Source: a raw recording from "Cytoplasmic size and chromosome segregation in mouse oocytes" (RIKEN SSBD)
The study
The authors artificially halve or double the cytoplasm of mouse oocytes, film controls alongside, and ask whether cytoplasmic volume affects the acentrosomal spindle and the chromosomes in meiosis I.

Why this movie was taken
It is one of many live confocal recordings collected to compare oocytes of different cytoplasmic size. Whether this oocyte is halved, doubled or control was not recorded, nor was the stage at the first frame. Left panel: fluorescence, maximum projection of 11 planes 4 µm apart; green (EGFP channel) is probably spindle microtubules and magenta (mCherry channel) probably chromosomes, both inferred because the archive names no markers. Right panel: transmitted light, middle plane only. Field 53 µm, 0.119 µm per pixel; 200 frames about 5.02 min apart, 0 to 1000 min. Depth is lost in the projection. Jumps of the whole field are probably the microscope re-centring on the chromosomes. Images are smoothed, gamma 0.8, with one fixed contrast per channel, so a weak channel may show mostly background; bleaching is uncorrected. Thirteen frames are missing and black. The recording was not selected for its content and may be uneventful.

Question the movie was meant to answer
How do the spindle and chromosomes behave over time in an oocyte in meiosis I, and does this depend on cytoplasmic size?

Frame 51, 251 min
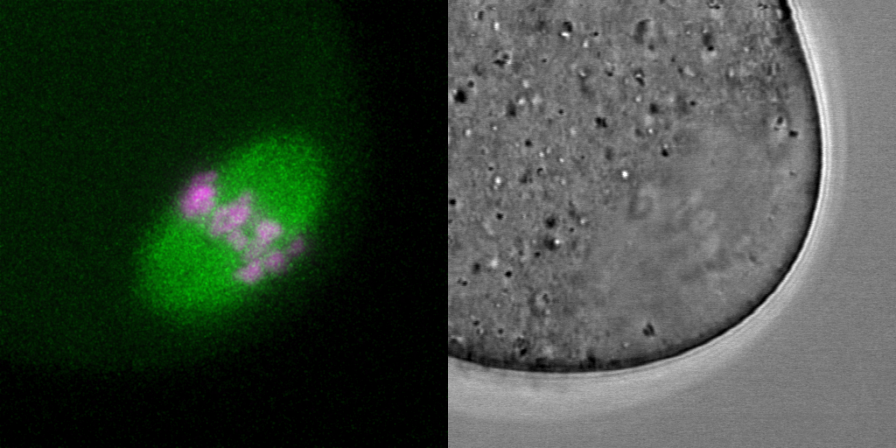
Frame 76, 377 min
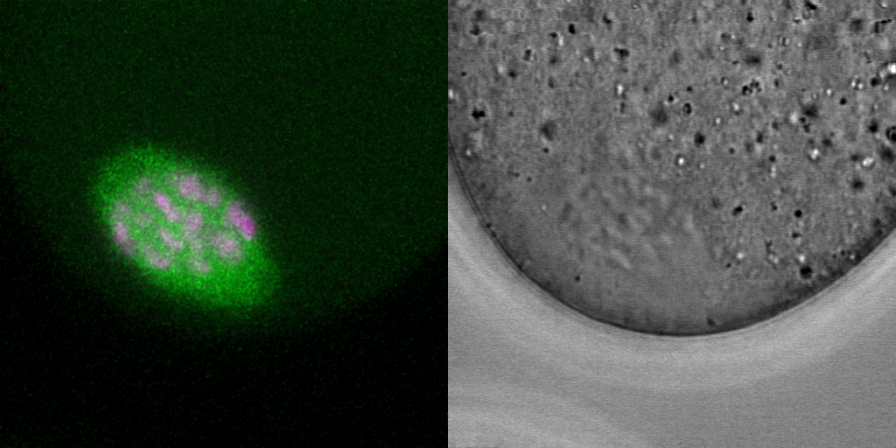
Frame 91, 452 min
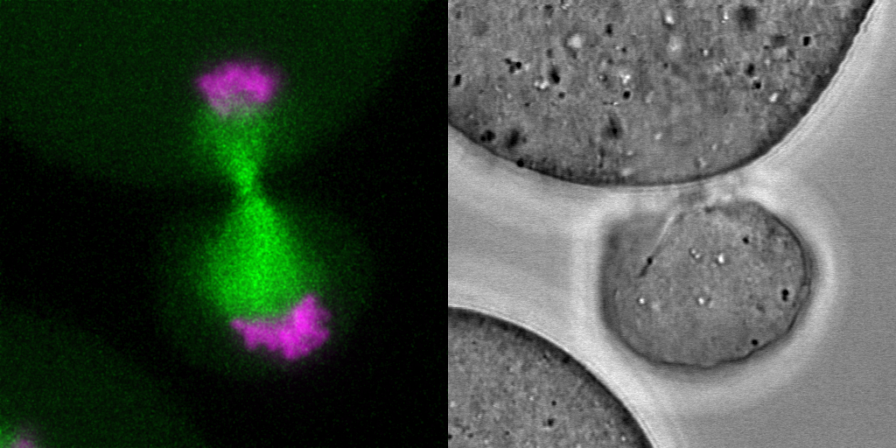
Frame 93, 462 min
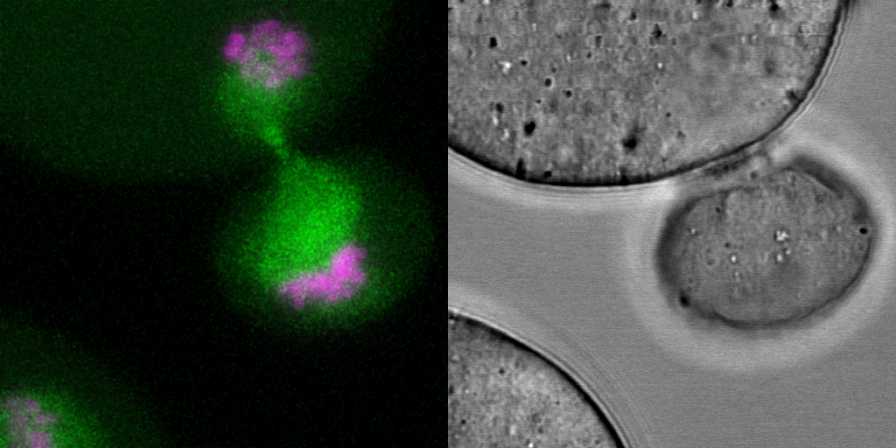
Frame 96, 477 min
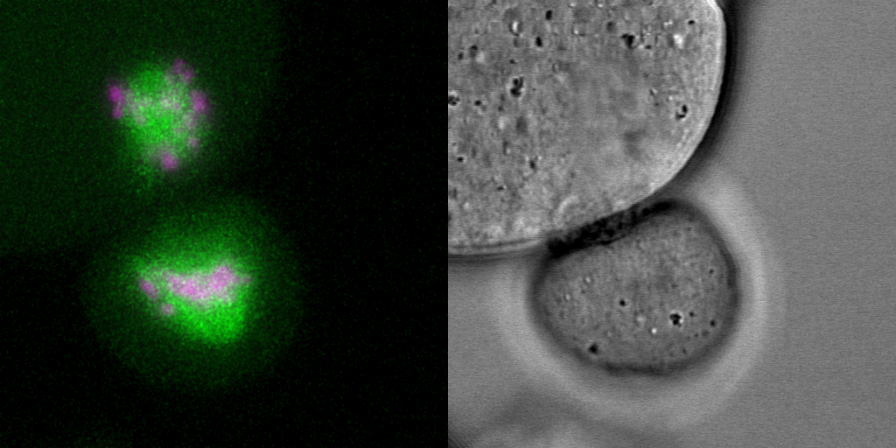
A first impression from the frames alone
Chromosomes may really lose tight alignment just before anaphase; tilt alone fits poorly. Seen: a band roughly 5-6 µm thick (312-342 min) becomes a field of separate bodies spread about 15 µm along the spindle axis (367-377 min), and anaphase begins by 382 min. My notes blamed a tilt of about 30°. Rough geometry, estimated from the contact sheets, disagrees. A disc 15 µm wide and 5 µm thick tilted by 30° would spread only about 12 µm. A spread near 16 µm needs about 70°, and that would make a 25 by 14 µm spindle look almost round. The spindle instead stays about 25-27 µm long, one end looks pointed at 367 min, and several bodies at 377 min are elongated along its axis, as in a side view. Inference: bivalents may oscillate or lose alignment, or cohesion may be starting to fail, before visible anaphase. An intermediate tilt of a spindle that was lengthening at the same time remains possible. This bears directly on the study's question, because anaphase with unaligned chromosomes would suggest a permissive checkpoint.

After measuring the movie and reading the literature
Chromosomes seem to spread just before division
In one mouse egg cell the chromosomes appear to spread along the spindle in the last 25 minutes before they separate; the spindle seems to tip towards the viewer at the same moment, but a simple tip does not explain all of the spread, and the flattened images cannot show whether the chromosomes really moved.

The cause cannot be settled here: it needs each chromosome's depth, and only maximum projections are available. Projection could have produced part or all of what is seen.

What is seen is one event in one oocyte. In the last 25 min before the homologs part, the chromosome band becomes a field of separate bodies. Axial SD is 2.06 ± 0.35 µm in frames 51-71 and 3.73-4.49 µm in 5 of 5 frames 72-76, with no overlap.

The first reader set tilt aside because the spindle stays 25-27 µm long. That is wrong: at the same step its projected length falls from 24.6 to 21.4-23.7 µm and its area by about 12%, at constant width and at all three thresholds tried. This is what tipping out of the plane predicts. The correlation of spread with length (r = -0.85, frames 60-76) is essentially one step. The spindle also turns in plane, and both chromosome sets are broad at frame 77, as oblique discs would be, though scatter carried through separation would look the same. L32 shows a plate turning from edge-on to face-on, over about 30 min.

Tilt of a simple aligned plate is nevertheless not enough. A rule linking spindle length to plate spread works in L32 (r = 0.80, no residual of 1.0 µm or more in 108 frames). L21 has none in 40 either, although there the rule predicts nothing (r = -0.21). Here 5 of 5 frames exceed it by 1.0-1.65 µm. The plate is skewed relative to the spindle in the same 5 frames and in 0 of 134 elongated plates in L32 and L21, and it narrows across the spindle, which rigid tilt does not predict. An oval plate and spindle, deeper in z, could account for the excess and skew; generous ranges reach the observed spread in at most 17% of draws per frame. Bright-field cues were mixed: a possible depth gradient, not specific, and a per-body test with no support.

I put tilt alone at about 40%, tilt plus real axial loosening at about 40%, and loosening with little tilt at about 15%. Early cohesin failure has no positive evidence.

None of three other movies shows such a late step; L13 is hard to judge. Treatments are unknown, so nothing follows about cytoplasmic size or the checkpoint.

Anaphase with misaligned chromosomes is claimed in the source abstract and described in PMC7125192, the nearest paper opened. Only the sudden late loosening would be new, and it is unproven. The label "known kind" applies if the loosening is real; otherwise this is a projection effect.

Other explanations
1. Real axial loosening with little or no tilt (about 15%). For: the excess, skew and narrowing above. Against: simultaneous projected spindle shortening, although a real shortening of an in-plane spindle is not excluded; two bodies would move 4.2-4.6 µm in about 10 min, fast beside about 0.1 µm/min quoted for plate chromosomes in PMC6680117.
2. Early homolog separation or cohesin failure before 382 min (about 3%). For: rod-like bodies along the axis at 76, by eye. Against: no two-group structure by eye in 72-76; stretched bivalents are normal at metaphase. No cohesin or kinetochore marker.
3. Splice, drift or segmentation fault (about 2%). Against: the same bodies can be followed by eye, no black frame, spindle shortening independent of threshold.
Tilt alone (about 40%) and tilt plus loosening (about 40%) are under best_explanation.

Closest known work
Nearest: PMC7125192 (opened in part). Mouse oocytes scored before anaphase I: 15-21% of controls and 48-61% of soft-cortex oocytes have misaligned chromosomes; soft-cortex oocytes still enter anaphase; chromosome box width 11.2 µm in controls, 13.4 µm in soft oocytes. Same: a broad chromosome field before anaphase I. Differs: population scoring under a cortex perturbation, not a sudden widening of a tight plate. Left as new, if real: only that sudden late widening.
PMC3898714 (opened in part): meiosis I is described as unaffected by rare misaligned bivalents. Same: permissive anaphase. Differs: no late widening found in the passages read.
PMC6680117 (opened in part): 3D tracking, mainly meiosis II; plate chromosomes stay slow until anaphase. Differs: argues against fast late movement.
PMC12457643 (opened in part): mentions chromosome oscillations in the inner spindle equator, citing Takenouchi 2024 (not opened). Differs: not a plate-wide step before anaphase.
PMC12800424 (opened in part): cytoplasmic volume in embryos; different stage.

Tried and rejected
Structure-from-motion on nine hand-matched bodies, frames 70-74: residual 0.54 µm, but steady real spreading would also fit, and the recovered depth (SD 9.2 µm) is not credible. Pairwise affine fits: 0.35 µm for 72 to 73, but 1.05 µm for 71 to 72, across the step itself; so coherent motion is shown only after most of the step.
Granule registration for cell rolling: correlation 0.16-0.54 throughout; uninformative.
Bright-field brightness against axial position, per pixel: r mostly 0.2-0.36 before and during; not discriminating.
Bright-field contrast sign along the axis: same sign in 8 of 8 frames 69-76, hinting at a depth gradient, but L21 gives a run of 6 (frames 66-71) with an edge-on plate.
Bright-field value of nine bodies before the step against later displacement: r = 0.30, p = 0.43; controlling for starting position r = -0.72, p = 0.014, sign not interpretable without calibration.
Bright-field contrast at the axial ends: does not drop, against a steep tilt if focus is shallow; depth of focus unknown.
L21 itself shows no relation between predicted and observed spread (r = -0.21), so only L32 (r = 0.80) validates the tilt rule across real turns.

